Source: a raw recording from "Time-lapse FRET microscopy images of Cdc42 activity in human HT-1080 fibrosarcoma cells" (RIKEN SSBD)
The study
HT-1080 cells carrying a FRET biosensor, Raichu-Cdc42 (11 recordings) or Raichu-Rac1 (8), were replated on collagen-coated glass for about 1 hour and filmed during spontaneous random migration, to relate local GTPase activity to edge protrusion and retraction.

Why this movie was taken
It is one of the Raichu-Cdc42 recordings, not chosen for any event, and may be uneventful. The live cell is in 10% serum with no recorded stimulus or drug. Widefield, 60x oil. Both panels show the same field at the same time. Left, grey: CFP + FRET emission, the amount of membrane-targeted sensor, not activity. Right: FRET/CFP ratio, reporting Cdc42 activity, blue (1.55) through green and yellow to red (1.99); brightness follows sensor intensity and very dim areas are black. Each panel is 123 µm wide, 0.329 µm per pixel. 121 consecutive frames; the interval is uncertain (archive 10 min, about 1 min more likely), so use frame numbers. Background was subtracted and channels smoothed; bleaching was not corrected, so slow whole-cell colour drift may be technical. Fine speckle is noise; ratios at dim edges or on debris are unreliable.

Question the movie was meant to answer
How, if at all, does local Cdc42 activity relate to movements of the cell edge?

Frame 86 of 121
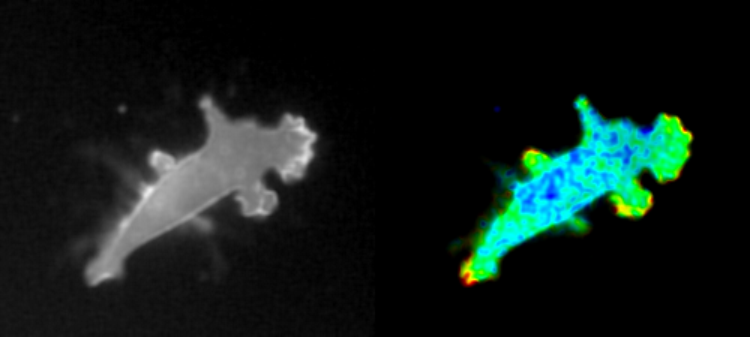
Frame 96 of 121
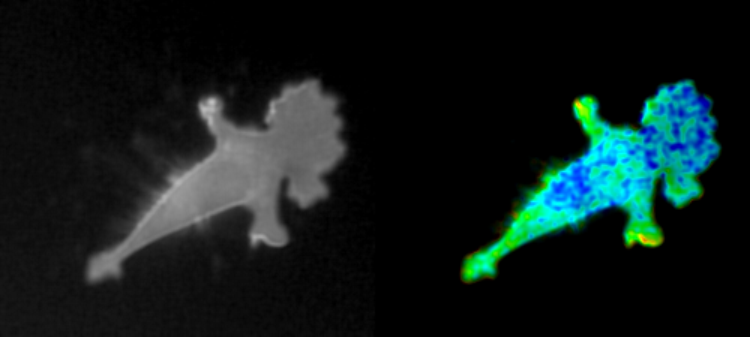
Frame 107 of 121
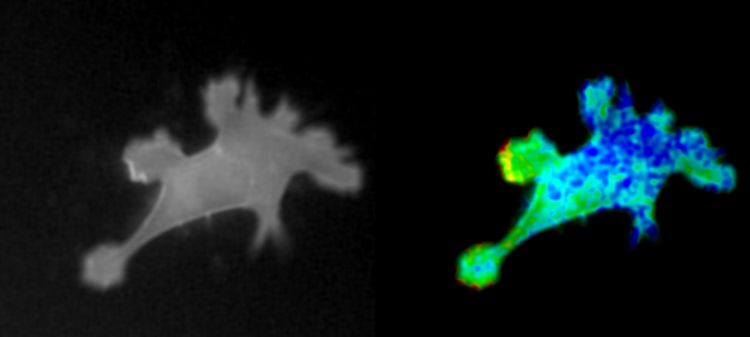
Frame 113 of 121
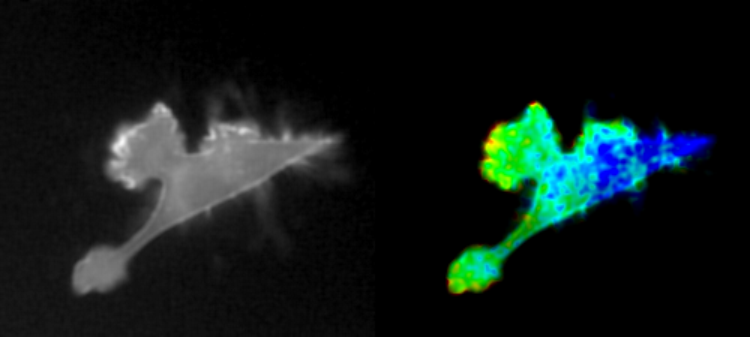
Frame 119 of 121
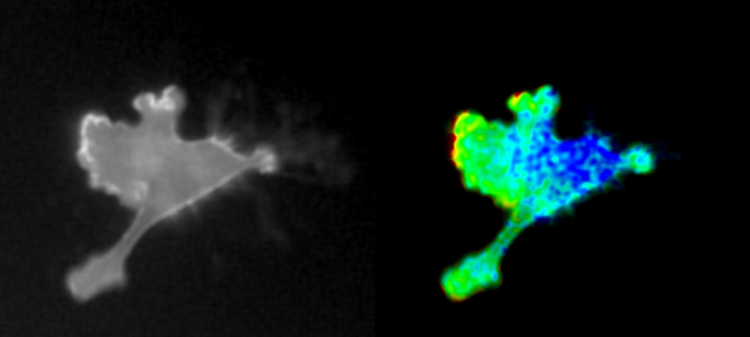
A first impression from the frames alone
A low-Cdc42 domain appears to spread from the failing front through half the cell, and the lobes it reaches retract in turn. Seen: the lamella becomes as low as the nuclear region by frame 96. Low ratio is then strongest in its upper part (100-101), extends into the adjoining body (103-107), reaches the lower fork and upper lobe (107-109) and covers that half by frame 110, while the opposite lobe and former tail tip stay active. Those neighbours then withdraw. Uniform bleaching would not leave this growing contrast. Inference: a spreading or diffusing inactivator, or depletion of GEFs by the new flank front, may retire a whole side. The notes treat these as separate lobes; a similar but briefer zone spans both prongs and the body at frames 76-79.

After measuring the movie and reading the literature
One cell side loses Cdc42; wave unproven
As one cancer cell turned, half of it lost Cdc42 activity and pulled back while the other half stayed active, but the measurements cannot show that the loss travelled as a wave, and activity tracking local edge movement explains much of it.

What could not be shown comes first. No mechanism can be tested in this recording, the event was seen once in one cell, and the tests for a travelling low-Cdc42 front were uninformative or negative.

What is seen: between frames 88 and 113 this HT-1080 cell gives up its old front and builds a new one on its left flank. The upper lamella falls from 1.71 to 1.58, body centre from 1.66 to 1.58, and upper lobe and lower fork from about 1.75-1.79 to 1.58, while tail and flank lobe hold at about 1.72-1.78. Half-cell contrast reaches 0.117 at frame 111, the movie's maximum. Bleaching would not spare the rear; the putative nucleus stays still, then moves away, and body intensity is nearly constant. The domain is visible in single frames, so temporal averaging did not make it. Widefield projection, smoothing and clipped low colours limit fine boundaries, and the kymograph can manufacture a moving one by pooling lobes. The excerpt was also picked for being striking.

Is it a spread? A front starting at the lamella fits slightly better than simultaneous dimming, but 9-11 of 40 arbitrary origins fit better. Separate lobe timings fit better again, yet more than half of random five-part partitions match them, so neither picture is demonstrated. In an unsupervised scan, a front won in 1 of 52 overlapping windows over four movies, a test biased toward the richer model.

Do lobes dim and then retract? Half the fall comes at or before the area peak in 4 of 4 lobes, and the upper lobe's ratio leads its area rate by about 3.5 frames; both favour the first reader. In the other three lobes ratio follows growth rate within half a frame, so a lobe dims as its growth slows. Across 4 of 4 movies edge ratio tracks edge motion, motion leading by roughly 0.5-1.5 frames; the interior measure shows that lead in 3 of 4. A model fitted before frame 86 predicts this episode with r 0.61 against 0.64 in training, but under-predicts the far-side fall and near-side rise, leaving room for cell-wide competition.

The nearest paper opened, PMC4669460, already reports that retraction precedes Cdc42 inactivation and that local protrusion goes with retraction elsewhere. PMC6240110 finds Cdc42 gradients set by GEF distribution rather than diffusion. What remains is a description of one half-cell interior domain.

Verdict: ordinary repolarisation is most likely (0.65); a spreading inactivator is unproven (0.12), not excluded.

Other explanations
Probabilities overlap where noted.
1) Spreading inactivator from the old lamella: 0.12. For: front fits slightly better than synchrony; half-fall precedes or meets the area peak in 4 of 4 lobes. Against: lamella is not a special origin (9-11 of 40 seeds better), corner lobe spared for several frames, no lagged neighbour correlation. Not excluded: the fit margins are small.
2) Cell-wide competition, e.g. GEF or active-pool depletion by the flank front: 0.35 as a contributor, overlapping with the best explanation. For: far/near residuals of the edge-motion model, shared 105->106 fall in body, corner lobe, fork and upper lobe (-0.02 to -0.06; partly jitter). Against: lamella decline begins at 88, before the flank lobe regrows at about 98-100.
3) Nucleus or thickness: 0.05. Against: checks.
4) Bleaching, focus, jitter or colour clipping as the whole cause: 0.03. Median drifts down and jitters, and up to 7% of pixels clip, but the rear half does not fall.

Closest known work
Nearest opened: PMC4669460 (passages): same cell line and sensor, probably the same data; retraction precedes inactivation, and local protrusion accompanies global retraction. Left as new: only the description of a half-cell interior low domain during one turn.
PMC6240110 (opened, passages): Cdc42 gradients follow GEFs with uniform GAP activity, not set directly by diffusion or retrograde flow; optogenetic and micropatterned cells.
PMC10881163 (opened, passages): Cdc42 active in protrusions, absent from retracting fibroblast tails; no spreading zone.
PMC4766498 (opened, passages): Cdc42 stays active during induced retraction in REF52; opposite edge behaviour under drug pulses.
PMC7380942 (abstract only): propagating Rac/Rho waves. PMC5916526, PMC4728132 (abstracts only): competition between GTPase clusters, theory and yeast.

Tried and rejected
Brightest-region centroid for the nucleus jumped; replaced by texture matching. Tail-referenced change points are biased by the tail's dip at 91-94; refitted raw and rear-half corrected. My first reading, that lobe timing beats a front and so lobes switch off separately, was withdrawn: random partitions do as well. Synthetic fronts with added noise were recovered as fronts (0.796 v 0.753), so the method can see a clean front, but real margins are much smaller. The kymograph pools different lobes at equal axial distance and can create an apparent boundary.

